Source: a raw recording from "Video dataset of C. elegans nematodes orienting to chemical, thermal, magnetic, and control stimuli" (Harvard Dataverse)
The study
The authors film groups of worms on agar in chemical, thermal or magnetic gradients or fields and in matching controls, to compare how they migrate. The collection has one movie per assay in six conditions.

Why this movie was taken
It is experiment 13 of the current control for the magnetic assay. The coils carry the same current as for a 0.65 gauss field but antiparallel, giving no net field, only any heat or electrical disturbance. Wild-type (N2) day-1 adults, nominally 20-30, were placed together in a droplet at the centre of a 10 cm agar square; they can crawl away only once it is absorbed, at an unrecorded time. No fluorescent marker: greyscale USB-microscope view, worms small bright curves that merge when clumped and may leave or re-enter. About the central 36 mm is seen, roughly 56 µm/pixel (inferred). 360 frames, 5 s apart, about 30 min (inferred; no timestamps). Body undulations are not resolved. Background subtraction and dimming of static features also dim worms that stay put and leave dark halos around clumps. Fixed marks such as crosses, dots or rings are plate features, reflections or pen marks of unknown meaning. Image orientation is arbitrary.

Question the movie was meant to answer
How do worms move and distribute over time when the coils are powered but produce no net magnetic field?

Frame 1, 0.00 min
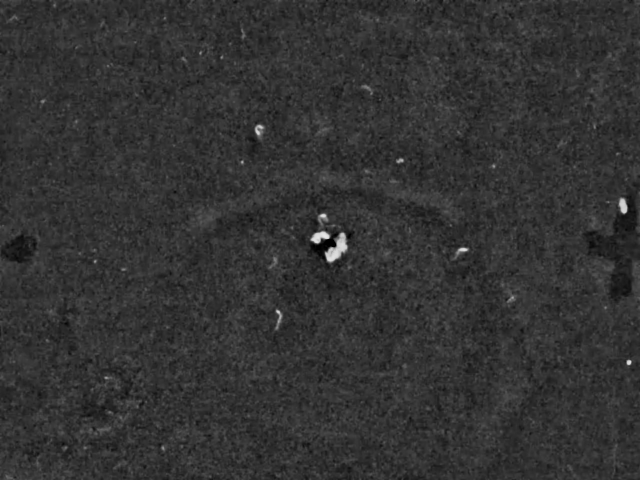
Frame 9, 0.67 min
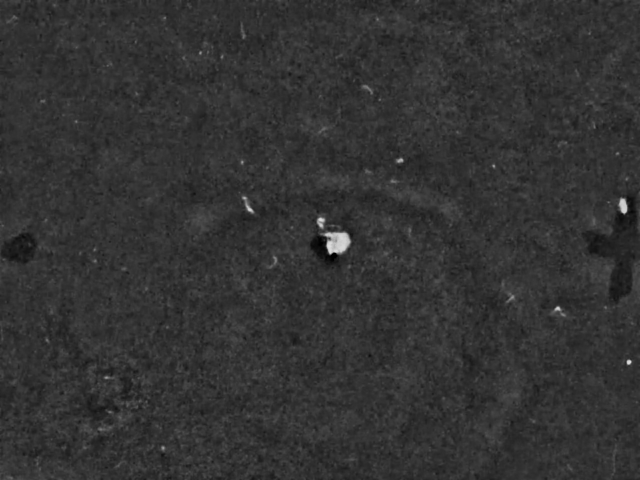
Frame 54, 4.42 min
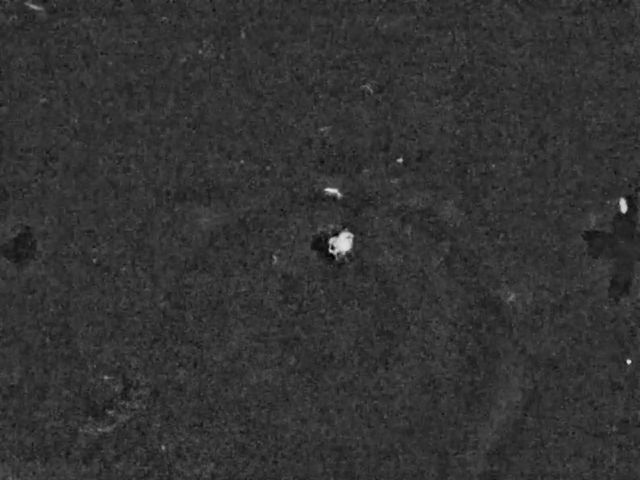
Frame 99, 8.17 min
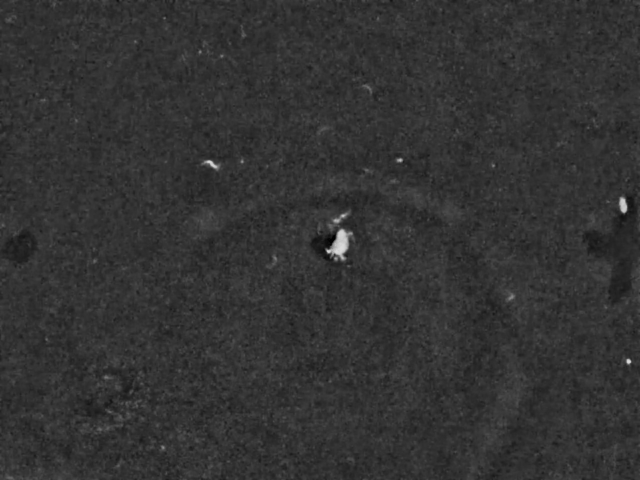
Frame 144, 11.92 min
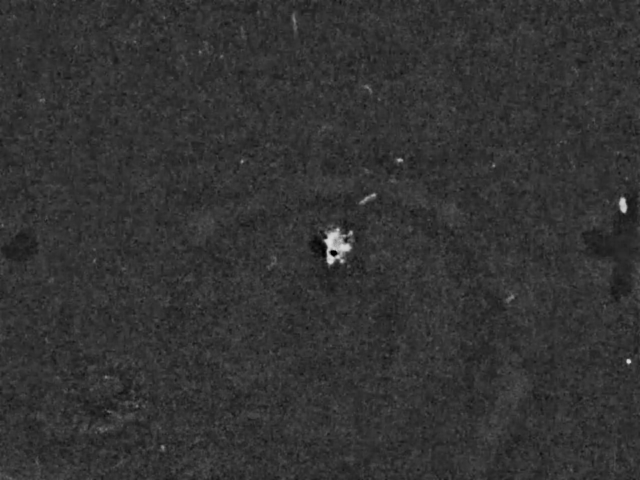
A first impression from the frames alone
Worms come back to the clump from several millimetres out. Frames: a loose worm about 5 mm away joins within the first 40 s, a worm 5 mm out rejoins by 19.4 min, the curled worm rejoins from about 6 mm at 24.1 min, and late loops reach the clump at about 29.3 and 29.8 min, the last after a nearly straight 4 mm approach. Established: N2 is a solitary strain on food, yet ascarosides and moisture can attract worms. Inference: the number of returns looks high for undirected search from a target only about 2 mm wide, but frequent local-search turning also produces returns.

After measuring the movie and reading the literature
Worms' returns to the clump fit chance
In one control film, five of ten worms that crawled more than 4 mm from their group came back to it, which is not clearly more than random turning would give, although a weak pull towards the group cannot be excluded.

What cannot be tested comes first: no movie has an empty droplet or pheromone-less worms, so no cause of return can be assigned. What can be tested is whether returns exceed chance and whether worms turn towards the clump.

The returns are real. Of ten worms seen to leave and pass 3.9 mm, five rejoined (far points 5.6, 6.3, 7.1, 9.5 and 5.9 mm), two left the view and three were still out at the end. One rejoining, at frame 326, was not on the first list. A sixth worm, 5.1 mm out at frame 1, joined within 25 s. One worm stayed within 6 mm for 33 frames without rejoining.

Restarting each worm at its own position and heading, with measured steps and random turn sign, gives 2.9 returns in ten, and five or more about 12% of the time (0.06-0.21 over settings). Including the worms loose at frame 1 gives 6 of 13 against about 4, P 0.16-0.20. The excess points towards homing but is not clear. The last returner's straight run-in is straight only near its end; its whole approach has straightness 0.60.

Returns from 5 mm occur in four of five other movies. Pooled, 11 of 71 departures are linked returns against 12.8 expected; counting eight arrivals with no linked departure gives 19 against 23.9, an inexact comparison because half the departures lose identity. Pooled turns are 52.3% towards the clump (CI 48.6-55.7), and sharp turns are fewer when moving away, the reverse of attraction. Synthetic worms with a homing bias of 0.2 or 0.3 would give 56% or 60%, so strong homing is excluded in the pool and weak homing is not.

Evidence the other way: CURRENTCTRL_6 shows 55-59% of turns towards the clump and holds seven of the eight unlinked arrivals; NOFIELD_3 shows 65% far out; and the main movie's excursions turn sharply more often when moving away. LINMTX_8 shows 38%, the opposite.

Processing: background dimming cannot create moving worms, but merging hides identity and contact within about 2 mm of the clump, so "rejoin" means merging with it in the image. The cropped view and the movie's end cut excursions short; the main-movie null has the same limits. Scale and frame interval are inferred.

Local search off food is well described and is the likely, but here inferred, reason for chance returns. The preprint was not readable. The observation stands; the suggestion of too many returns is unsupported.

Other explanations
Weak attraction to the clump by worm odours, ascarosides or CO2: about 12%. For: main 5 of 10 against 2.9; CURRENTCTRL_6 turns and unlinked arrivals; main-movie sharp turns. Against: no pooled excess, pooled turn direction unbiased, pooled sharp turns opposite.
Attraction to droplet moisture or salts: about 4%. The clump lies on the release spot, so it cannot be separated from the above; same evidence.
Following old tracks or agar ridges: about 2%. Some returners came back by visibly different routes; not tested formally.
Identity swaps or processing: about 2%. The main late worms were hand-linked and compared with frames. Swaps and losses are a real problem in the denser other movies.
Coil heat: not testable here; returns also occur with the field cancelled (NOFIELD_3), but coils are powered there too.

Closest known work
Nearest: PMC4358340 (opened), local search off food for about 15 min with sharp turns that keep worms near the start. Same: undirected turning keeps worms close. Left as new: only the return counts and the null test for these films.
PMC12310198 (opened): decaying stochastic reorientation rate off food; no clump as target in the passages read.
PMC3818405 (opened): compares off-food paths with correlated random walks, 28-29% more directed than the walk. Same kind of null; it warns that such a null can misstate long paths.
PMC6522220 (opened): on food, npr-1 worms cluster by edge reversals, speed switching and taxis with a cut-off of one worm length; N2 disperse. Differs: on food, short range.
PMC3254649 (opened): indole ascarosides attract N2 hermaphrodites; supports the rival, but uses added compounds.
PMC5543152 (opened): other ascarosides repel N2; opposite sign.

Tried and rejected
Automatic tracking of the last 70 main-movie frames was rejected for swapping worms and catching a stuck worm near (370,197); a-g were hand-linked. The main-movie self-return rate (11/87) was not used as the null for 5/10: those worms are faster, nearer the border, and points overlap. Single-movie turn biases point both ways and come from many intervals, so none is claimed, but all that leave 50% are listed above. An empty-droplet or daf-22 test is impossible here. The first draft omitted the 8 unlinked arrivals and the CURRENTCTRL_6 bias and gave 73 departures; a check counts 71.

